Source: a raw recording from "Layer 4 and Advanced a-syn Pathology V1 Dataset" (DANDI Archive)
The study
Alpha-synuclein preformed fibrils, which seed Lewy-like aggregates, were injected into mouse primary visual cortex (V1), and neuronal calcium was later imaged there in vivo. Thy1-jRGECO1a mice were used for the advanced stage.

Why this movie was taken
It is one of many recordings made to follow V1 activity, here 12 months after injection in a live mouse. The file does not say whether this mouse got fibrils or was a control. The run is labelled DG, read as drifting gratings; stimulus times are not stored. Two-photon imaging of jRGECO1a, a red calcium indicator in excitatory neurons, brighter when they fire; it does not label aggregates. Left: fluorescence, fixed contrast. Right: same field, dF/F above each pixel's 30th percentile, black 0% to white +50%, dim pixels damped; fine speckle is noise, embossed edges are tissue motion. Excerpt of raw frames 781-1380 of 1500 (10 Hz), 4 averaged per frame: 150 frames, 0.4 s apart, 0 to 59.6 s. Rigidly aligned and smoothed in space and time, so brief events are blurred; bleaching uncorrected. Scale not recorded; the view may be rotated or mirrored. Not chosen for its content; may be uneventful.

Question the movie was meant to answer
During a visual stimulation run, does calcium fluorescence change in this field, and if so where, when and how strongly?

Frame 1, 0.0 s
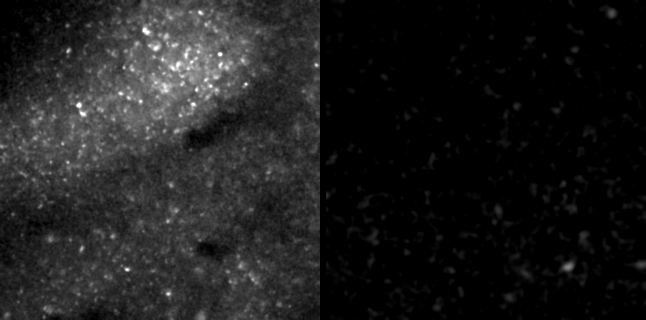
This is living mouse primary visual cortex, where excitatory neurons carry jRGECO1a, an indicator that brightens as calcium enters firing cells. In other work on V1, many such neurons fire selectively to a grating's orientation and direction, and each burst opens voltage-gated calcium channels. jRGECO1a then rises within a fraction of a second and falls by half within roughly 0.1-0.4 s once firing stops (PMC6181368, PMC4846379). The run asks whether this tissue still produces such transients 12 months after injection. Alpha-synuclein aggregates could disturb synapses and excitability, but this mouse may be a control, and aggregates are not labelled.

The tissue resolves mostly as diffuse neuropil, the felt of dendrites and axons, with few clear cell bodies. A brighter territory is studded with compact puncta, which could be neurites cut in cross-section, indicator accumulated in lysosomes (known for jRGECO1a, PMC4846379) or age-related lipofuscin; only those that fluctuate would report activity. The dark, elongated gaps are probably blood vessels, which exclude the indicator, and the broad shading may come from vessels above or uneven depth.

At this moment the network looks quiet: the bright, punctate territory is almost flat in dF/F, so its brightness is resting signal. A few weak spots in the dimmer tissue may be small calcium rises or noise; their persistence and decay will tell.

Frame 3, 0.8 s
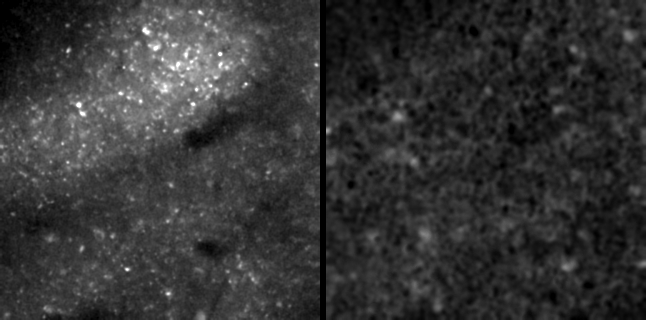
The cortex moves out of its quiet state: within 0.8 s a weak rise spreads through nearly the whole field, reaching roughly 8% dF/F by 0.8 s. The bright puncta keep almost the same contrast while the diffuse tissue between them brightens. That points to neuropil, where many dendrites and axons take up calcium together under shared visual input or an arousal-related change in cortical state. A general brightness change should have lifted the puncta in proportion, and a large depth shift should have altered their pattern.

A few sites rise above this background. One, in the dimmer tissue, coincides with a faint ring that becomes clearer by 0.8 s, possibly a neuron's cytoplasm around an indicator-free nucleus, which would brighten in this way if the cell fires. Another active spot, in the dim tissue beyond the smaller dark gap, persists through all three frames, making pure noise less likely. The brighter territory, flat earlier, now joins the rise, but its puncta do not brighten as a group, as expected if most hold inactive indicator.

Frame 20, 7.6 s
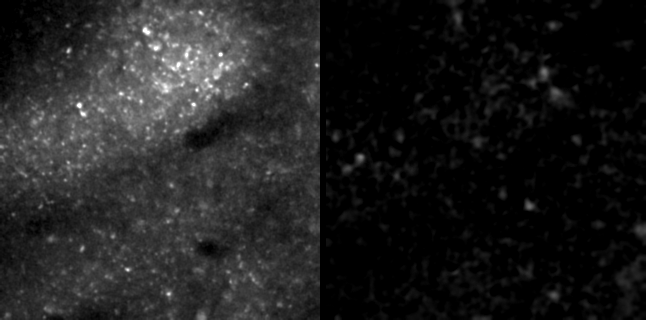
The cortex now produces discrete calcium transients on top of a fluctuating background. The field-wide signal eases to about 4-5% by 3.2 s, recovers to about 10% at 4.0-5.2 s, then drops to near baseline at 7.6 s. That recurrence fits waxing and waning neuropil drive. The puncta soften slightly from about 5 s until the end of this interval, so a small tissue movement may shape part of the last fall.

The compact events are harder to explain by movement. At 5.2 s several separate sites brighten, including the faint ring from 0.8 s; its return after weakening, then its decay by 6.4 s, strengthens the case for a neuron. At 6.0-6.4 s a small group ignites within the bright territory near the larger dark gap, one site reaching about 50% dF/F or more. It has fallen back by 7.6 s while two neighbours stay weakly raised, so the group does not decay as one. These are probably separate somata or dendrites, some perhaps belonging to one cell. The bright territory is therefore not only resting signal; some structures there are active.

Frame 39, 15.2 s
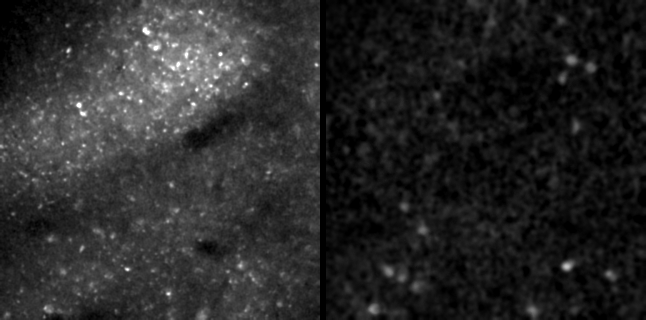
The cortex falls quiet, then different sets of cells become active in turn. The strong site from 6.4 s rises again weakly at 8.0-8.4 s. By 9.6 s almost no site is active and the diffuse signal lies about 8% below its usual level, so neuropil drive has lapsed. Recovery starts locally: a site at the bright territory's outer margin is rising by 10.0-10.4 s against the dark background. At 10.8-11.2 s a weak diffuse rise returns, stronger on one side of the field, as regional neuropil drive would produce. Two sites in the bright territory, one beside the larger gap and one at the territory's far end join, the strongest approaching 40-50% dF/F. The two brightest persist faintly at 12.8 s after the background has dropped, and are gone or nearly so by 14.0 s, as expected once firing stops and calcium is cleared.

A second set then switches on. A structure just beyond the smaller dark gap is raised at 12.8 s and strong by 13.2 s, and a loose cluster in the dimmer tissue follows by 13.6 s; both are still raised at 15.2 s as the background holds a small rise. Changing membership would fit gratings recruiting differently tuned neurons, though without stimulus times spontaneous activity fits equally. Soft, rounded profiles emerge in raw fluorescence where sites are active, as firing somata would, while the puncta hold steady.

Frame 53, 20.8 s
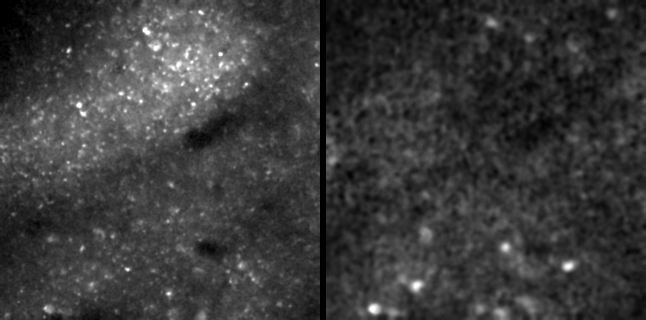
Two sites stay active while the rest of the field flickers, which separates local neuronal activity from the shared background. The structure just beyond the smaller dark gap remains raised in every sampled frame from 15.2 to 20.8 s, and has been since about 12.8 s, even as the field sinks below baseline at 16.0-17.2 s and again at 19.6-20.0 s. Since jRGECO1a should clear within about a second, this neuron is probably firing repeatedly. The other, at the margin of the dimmer tissue, fades by 18.0 s just as the background rises, then recovers by 20.0 s, so the two are not simply following one signal.

At 20.8 s the dimmer tissue recruits more structures: one member of the earlier cluster and a new site on the near side of the gap, first raised at 20.0 s, become strong, and the faint ring returns weakly. The bright territory gains only a few weak spots. The field-wide rise within 0.8 s is probably renewed neuropil drive, because the bright puncta keep the same position and contrast through these swings.

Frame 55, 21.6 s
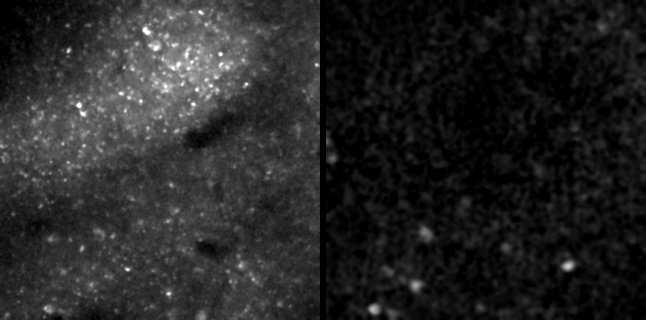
Most of the cortex drops back toward baseline while a few structures in the dimmer tissue stay active, so their calcium signals do not simply follow the field-wide one. The diffuse rise falls from about 10% to 2-3% dF/F by 21.6 s, as expected when shared neuropil firing wanes. Both dark gaps look darker as the signal around them falls, which fits less stray light from the neuropil above and below the vessels; the puncta do not shift or blur.

The local sites part company. The structure on the near side of the smaller gap, first raised at 20.0 s, drops from strong to weak within 0.8 s: its burst has probably ended and calcium is being cleared. The structure beyond the gap, active since about 12.8 s, stays strong, and the faint ring keeps its signal while its surroundings darken, so both neurons are probably still firing. Two members of the lower cluster dim but remain raised.

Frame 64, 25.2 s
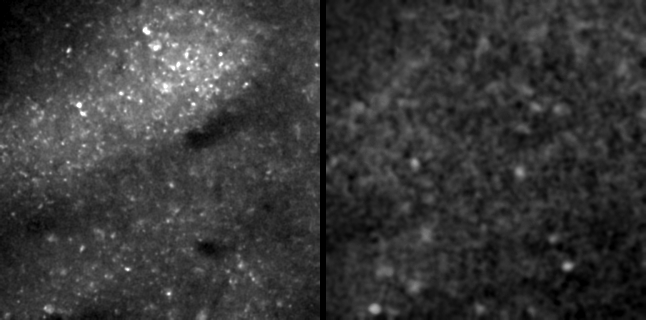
The cortex shows a turnover of local activity, with one lull in the shared signal. A site in the bright territory appears at 22.4 s, peaks by 22.8 s, weakens and is gone by 24.8 s, a time course that fits a short burst followed by calcium clearance. The lowest member of the dim-tissue cluster strengthens to a peak around 22.8-23.2 s, while the structure beyond the smaller gap stays bright. The ring neuron fades, suggesting its firing has waned.

At 24.0 s the diffuse signal falls about 5% below its usual level, and raw fluorescence dims with it. By 24.8 s most of the field has recovered. The bright puncta neither dim nor move through this dip, so it is probably a brief lapse of neuropil activity and not a change of depth or brightness. The structure beyond the gap and the lowest cluster member sink with the background yet remain above their surroundings, so their activity probably spans the lapse.

Afterward, a site at the lower margin of the bright territory is active at 24.8-25.2 s, and another below the larger gap strengthens by 25.2 s as the neuropil signal climbs to about 10%.

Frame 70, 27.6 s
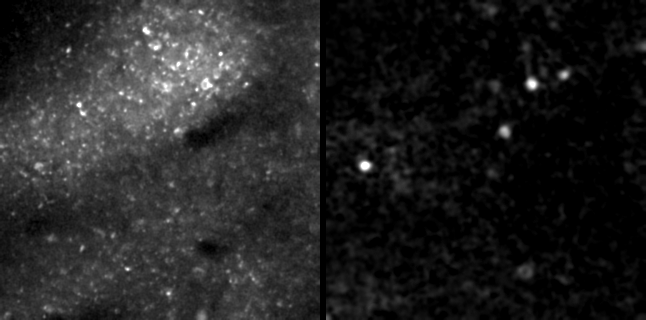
Activity in the cortex passes from the dim tissue to a different set of cells in the bright territory. Through 25.2-26.0 s the lower cluster, the site at the bright territory's lower margin, the ring neuron and the site beyond the smaller gap are raised. Most fade by 26.8 s, probably as firing stops and calcium is cleared, while the site beyond the gap lasts until about 27.2 s, ending some 14 s of sustained activity.

The new set rises in sequence. A site beside the larger gap starts weakly at 26.8 s, and another toward the far end of the bright territory jumps to about 50% dF/F by 27.2 s, as fast as a burst would produce. Two more strengthen by 27.6 s; the stronger forms a ring in raw fluorescence, so it is probably a soma, and a faint thread leading from it could be a dendrite. It is the same site that fired at 6.0-6.8 s, and the other three were among those active at 10.8-11.2 s, so these cells are recruited again.

The field-wide signal drops from about 7% to 1% at 27.6 s, as waning neuropil drive would produce, while these cells stay bright. The tissue makes only a small sideways jog here, too slight to create such rises. A switch in grating direction could recruit such a set, but spontaneous firing is equally possible.

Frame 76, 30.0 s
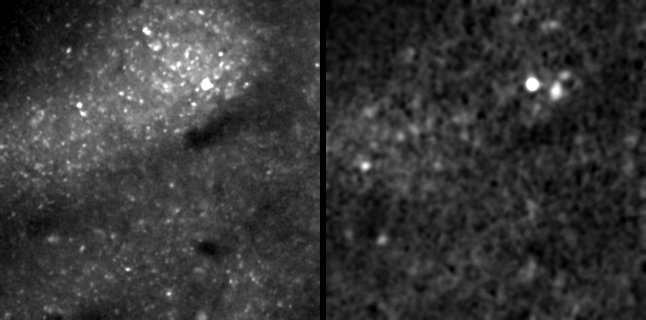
Neighbouring cells in the bright territory fire in staggered bursts, and one fires twice. The ring-shaped soma stays strong to 28.0 s, drops sharply by 28.4 s, then rebounds above 50% dF/F already by 29.2 s and holds there to 30.0 s, when its ring looks filled in raw fluorescence, perhaps only through display saturation. That dip and rebound probably reflect calcium clearance followed by a second burst.

During the dip a neighbour peaks at 28.4-28.8 s, then fades over about a second, as expected once firing stops. The alternation could reflect different tuning or chance; it does not show inhibition between them. The site beside the larger gap is nearly gone by 29.2 s, and the one at the far end, strong until then, is waning. A new site ignites beside the soma at 30.0 s.

Because these signals move in opposite directions, a common focus shift cannot explain them. The diffuse signal climbs gradually from 28.0 s to about 10% at 30.0 s, which suits renewed neuropil drive.

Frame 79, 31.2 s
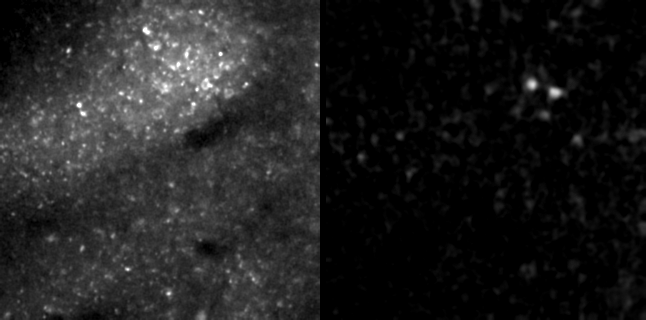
The small group of active cells in the bright territory grows, then its calcium signals fall. The ring-shaped soma stays above 50% dF/F through 30.8 s, so it is probably still firing or only slowly clearing calcium. Its neighbour climbs past 50% by 30.4 s, a second burst overlapping the first. This neighbour was also active with the soma at 6.4-7.6 s, so the pair is recruited together again. Two smaller sites, one just below this pair and one beyond the larger gap, emerge at 30.4 s and are clearest at 30.8 s. They could be other cells or dendrites of the same ones.

At 31.2 s all four weaken together, while the soma's ring reappears in raw fluorescence. The diffuse signal falls with them, from about 13% at 30.4 s to baseline at 31.2 s. That is within the reach of jRGECO1a in these mice, whose signal can halve in under 0.2 s once firing stops (PMC6181368), so a shared end of firing explains both. The puncta soften slightly at the peak, and a small movement may add to the change. The pair's persistence above the dark background still marks local activity.

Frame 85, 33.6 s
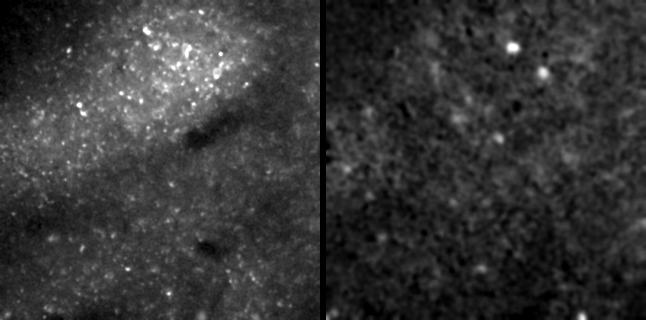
The earlier active group in the bright territory falls silent, and after about a second of near-quiet a different pair of structures becomes active. The previous pair is only faint at 31.6 s and gone by 32.4 s, consistent with calcium clearance. The whole field sinks about 9% below its usual level over the same period, one of the deepest lapses of neuropil signal in the movie so far.

Of the new pair, one shows a trace at 32.8 s. Both are clear by 33.2 s and reach roughly 50% dF/F by 33.6 s, which is fast enough for bursts of firing. Both appear as bright, cell-like profiles in raw fluorescence, one ring-shaped, so they are probably somata. A weaker site beside the larger gap rises with them, and a spot in the dim tissue below the smaller gap appears.

The diffuse signal returns to about 9%. The surrounding puncta stay in place, sharp and equally bright as the somata fill in, so calcium entry and not a change of focal plane probably lights these cells; a slight sideways movement leaves only small dark edges.

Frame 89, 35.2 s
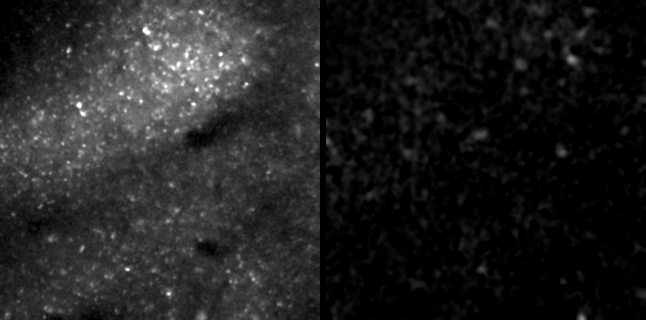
The two probable somata in the bright territory lose their signal, and weaker sites take over in a scattered sequence. The pair eases slightly at 34.0 s, falls steeply by 34.4 s and is gone at 34.8 s. The end of a burst and calcium clearance would produce that order. Their cell-like profiles fade from raw fluorescence while the neighbouring puncta stay unchanged, so firing is the likeliest cause of both their rise and their fall.

One site beside the pair appears at 34.4 s and is almost gone by 35.2 s, possibly a brief, weak burst. A second neighbour emerges at 34.8 s and fades slowly. A third, at the territory's outer margin, strengthens at 35.2 s while the background drops to baseline, so local calcium entry must explain it, not a general brightening.

In the dimmer tissue, the site below the larger gap stays weakly raised from 34.0 s, outlasting the diffuse signal. The spot below the smaller gap persists to 34.8 s, then nearly disappears.

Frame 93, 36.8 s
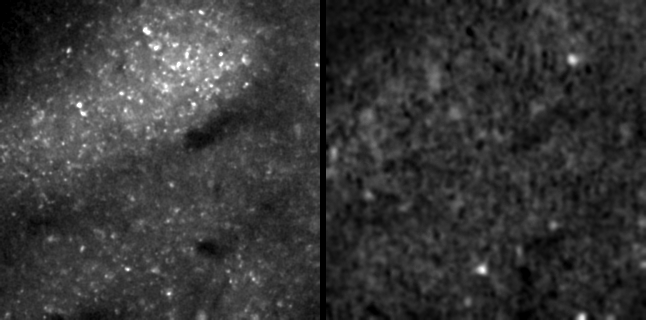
The cortex goes almost silent for about a second, then a few structures become active as the diffuse signal returns. By 35.6-36.0 s nearly every site is at baseline, including the neighbours that were weakly raised at 35.2 s, and the diffuse signal lies 6-8% below its usual level. Calcium clearance after weak bursts fits their loss, and a lapse of shared neuropil drive fits the wider fall, since the puncta hold their contrast.

The site at the bright territory's outer margin leaves only a trace through the dip, reappears at 36.4 s and is strong by 36.8 s, probably a second burst in the same structure. The spot below the smaller gap in the dimmer tissue, barely raised at 35.2 s, follows the same course and reaches near 50% dF/F. Both climb well beyond their surroundings, which favours local calcium entry.

The background rises to about 10% within 0.8 s, probably renewed neuropil drive. Several faint spots rise with it and cannot yet be called active cells.

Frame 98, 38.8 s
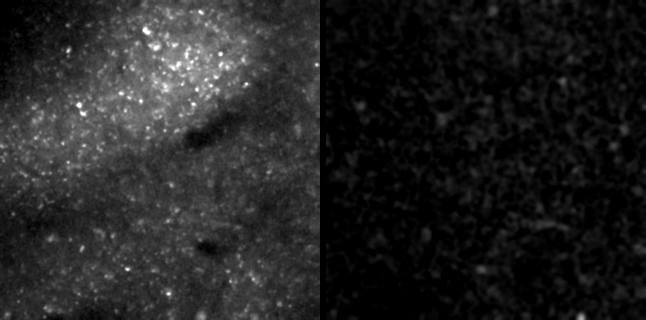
The cortex runs through another staggered round of local activity before falling nearly silent. The site at the bright territory's outer margin weakens from 37.2 s and is nearly gone at 37.6 s while the diffuse signal is still rising to about 13%, which fits the end of a burst and calcium clearance.

A dim-tissue site peaks at 37.6 s. A close pair in the bright territory builds from 37.6 s and peaks at 38.0 s; they could be two cells or parts of one. The ring neuron in the dimmer tissue is weakly raised and lasts through 38.4 s, outliving its brighter neighbour. The strong spot below the smaller gap holds until 38.0 s, about 1.2 s beyond its appearance near 50%, so its neuron probably kept firing.

By 38.8 s these leave only traces, and the background nears baseline as shared neuropil drive wanes over about a second. One site at the field's edge, beyond the smaller gap, stays bright, so local calcium there outlasts the fall.

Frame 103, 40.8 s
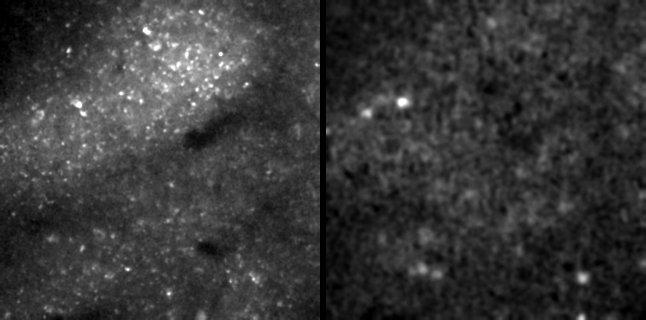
Local activity in the cortex almost vanishes for more than a second, then a few cells become active before the diffuse signal returns. From 38.8 to 39.6 s almost no site stands out, although the diffuse signal dips only about 3% below its usual level by 40.0 s, a shallower lapse than those around 9.6, 32 and 36 s. The edge site beyond the smaller gap that outlasted the earlier fall also fades over about a second, as calcium clearance would produce.

Recovery starts locally. At 40.0 s, against a dark background, a neighbour of that fading site and one structure in the bright territory show traces. By 40.4 s both are clear, and a second bright-territory structure has joined. The first of that territory's pair exceeds roughly 50% dF/F at 40.8 s, probably because its neuron fires a burst: a soft profile lights up beside resting bright puncta. Its partner matches a faint ring in raw fluorescence, so it is probably a soma. Puncta nearby soften slightly, so movement may shape both rises a little.

The diffuse signal jumps to about 10% only at 40.8 s, as two lower-cluster sites strengthen and the edge site returns. Shared neuropil drive probably lifts that background, and the earlier local rises cannot simply be its by-product.

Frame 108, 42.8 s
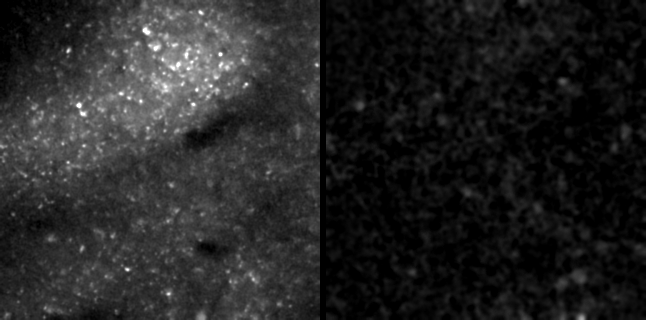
The cortex completes a round of local activity, then sinks back to near silence. The bright-territory pair stays strong at 41.2 s, weakens sharply by 41.6 s and is gone by 42.0 s, consistent with a burst ending and calcium being cleared. As the pair declines, the faint-ring neuron in the dimmer tissue rises, peaks at 41.2-41.6 s and fades over about a second. A loose patch beside the smaller gap follows a similar late course, perhaps dendrites or several weakly active cells. The lower-cluster pair fades earlier, and so does the site beyond the smaller gap that led the recovery, leaving a trace at 42.8 s. These offset time courses favour separate local calcium signals over one shared cause.

The diffuse signal peaks at about 14% at 41.2 s and falls gradually to 2% over 1.6 s, as waning neuropil activity and indicator decay would produce. The pair's soft profiles vanish from raw fluorescence while the resting puncta beside them remain, so the end of firing, not a change of depth, probably removes them. The larger gap darkens as the neuropil around it dims.

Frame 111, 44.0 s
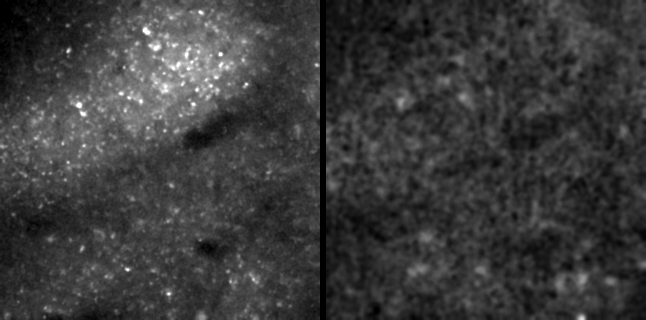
The cortex leaves its quiet state through a shared rise, with no strong local burst yet. Activity stays near baseline through 43.2 s, then the diffuse signal climbs in two steps to roughly 11% dF/F by 44.0 s. Renewed neuropil drive is the likeliest cause, since the puncta hold their position and contrast as it builds.

A few sites exceed the background. In the dimmer tissue, one is raised at 43.6 s, and the faint-ring neuron joins by 44.0 s with its ring visible in raw fluorescence, probably from weak firing. Beyond the smaller gap, two neighbouring sites strengthen from traces. A spot at the field's edge stays bright throughout, so its signal does not depend on the shared rise.

In the bright territory two weak spots appear at 43.6 s and strengthen. One lies beside resting bright puncta, exactly where a structure fired strongly at 40.8 s, so it is probably the same cell firing weakly, although a dark flank shows that slight motion contributes there.

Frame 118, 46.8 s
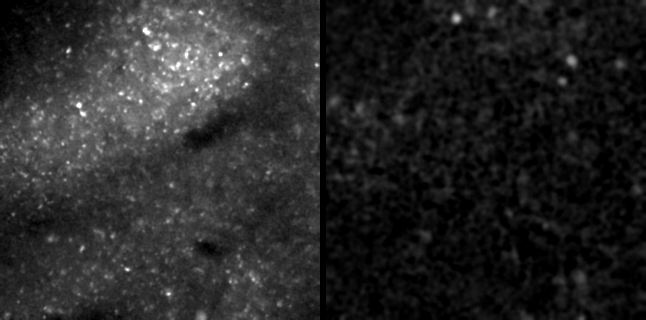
The faint-ring neuron stays active through a shared fall in signal, while local activity in the bright territory passes from one set of structures to the next. The diffuse rise eases from about 10% at 44.4 s to 6% at 44.8 s and 4% at 45.2 s, an ordinary decline for waning neuropil drive, then partly recovers at 46.0 s. The ring neuron holds its signal until 46.4 s and leaves a trace at 46.8 s, suggesting repeated firing followed by calcium clearance.

A small cluster in the middle of the bright territory is gone by 45.6 s. By then, sites toward the territory's far end are bright. They peak at 46.0-46.4 s, one later than its neighbours, and leave traces by 46.8 s. The spot beside resting puncta recurs at 45.6 s, probably a weak repeat burst in the cell that fired at 40.8 s, with slight motion adding its dark flank.

A third set follows: one site appears at 46.4 s, and two more at the territory's outer margin by 46.8 s, the stronger matching a rounded, probably somatic profile. They rise as the background sinks, favouring local calcium entry.

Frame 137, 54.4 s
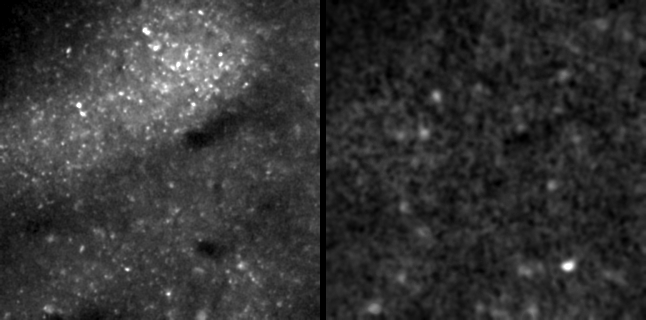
The cortex cycles through near-silence twice, while the structure beyond the smaller gap builds a strong local calcium signal. After a diffuse low of about -3% at 48.0 s, a shared rise to 8% at 49.2 s brings up scattered sites, including the ring neuron. By 50.4 s the background and most of these sites have collapsed, yet a site at the bright territory's margin is stronger, so its calcium does not track the shared signal. A small tissue movement accompanies this fall, so its shape is less certain.

At 51.2-51.6 s the diffuse signal reaches about 9% below its usual level, one of the deepest lapses so far. The structure beyond the smaller gap, a trace at 50.4 s, survives this low, strengthens by 53.2 s and reaches roughly 50% dF/F or more by 54.4 s. It is the same structure that stayed active from about 13 to 27 s, and the site at the margin of the dimmer tissue, its companion then, returns with it at 52-53 s. Repeated firing would explain the build-up, and a rounded profile brightens there in raw fluorescence beside unchanged puncta.

The diffuse signal returns first in the dimmer tissue and the near end of the bright territory, then more widely as two bright-territory sites appear. Regional neuropil drive would explain that unevenness.

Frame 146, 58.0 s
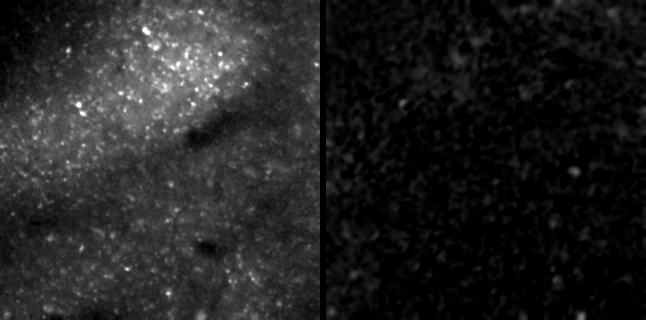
The cortex moves through one more round of staggered local activity, then sinks to near-silence. The structure beyond the smaller gap peaks at about 60-70% dF/F at 54.8-55.2 s and stays strong through 55.6 s, even as the background falls, so its neuron probably kept firing. It weakens sharply by 56.0 s while the diffuse signal is returning, so a shared dimming cannot explain its loss. Calcium clearance can be that fast, although the puncta are softening here, so a change of focus may contribute.

In the bright territory, two sites peak at 55.2 s and fade. A third, near its outer margin, builds as they decline and holds until 56.0 s, favouring separate calcium signals. The diffuse signal then surges to about 13% at 56.4 s. By 56.8 s another set appears, including a rounded profile that is one of the two somata active at 33.6 s, but blurred, dark-flanked puncta show real tissue movement at 55-57 s, so some of these rises are doubtful.

Almost everything nears baseline by 57.6-58.0 s as the surge ends and the tissue settles. One site below the larger gap persists weakly over a faint rounded profile: possibly a firing soma, or one newly in focus.

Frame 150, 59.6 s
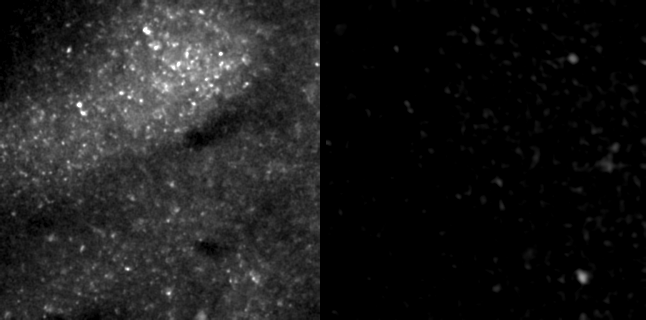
The cortex ends the excerpt with its shared signal sinking slightly below baseline, a milder lapse than those near 32 and 51 s, while two local sites become and stay active. Beyond the smaller gap, neighbouring spots appear weakly at 58.4 s. One, the structure that led the recovery at 40.4 s, strengthens by 58.8 s to perhaps 30-40% dF/F and holds to 59.6 s, while its partner fades. Because it rises as the background falls, renewed local firing is likelier than a shared brightening.

A second site, at the bright territory's outer margin, emerges at 58.8 s, peaks at 59.2 s and eases slightly. The tissue slips sideways just then, leaving dark flanks and streaks, so motion could explain some or all of it. Two weaker bright-territory spots fade within 0.8 s.

The site below the larger gap is nearly gone by 58.4 s. Clearance can be that quick, but the same slip leaves firing and movement unresolved there.

Overall, the movie supports brief, staggered local activity over a fluctuating neuropil signal. It cannot establish visual tuning or any effect of alpha-synuclein.

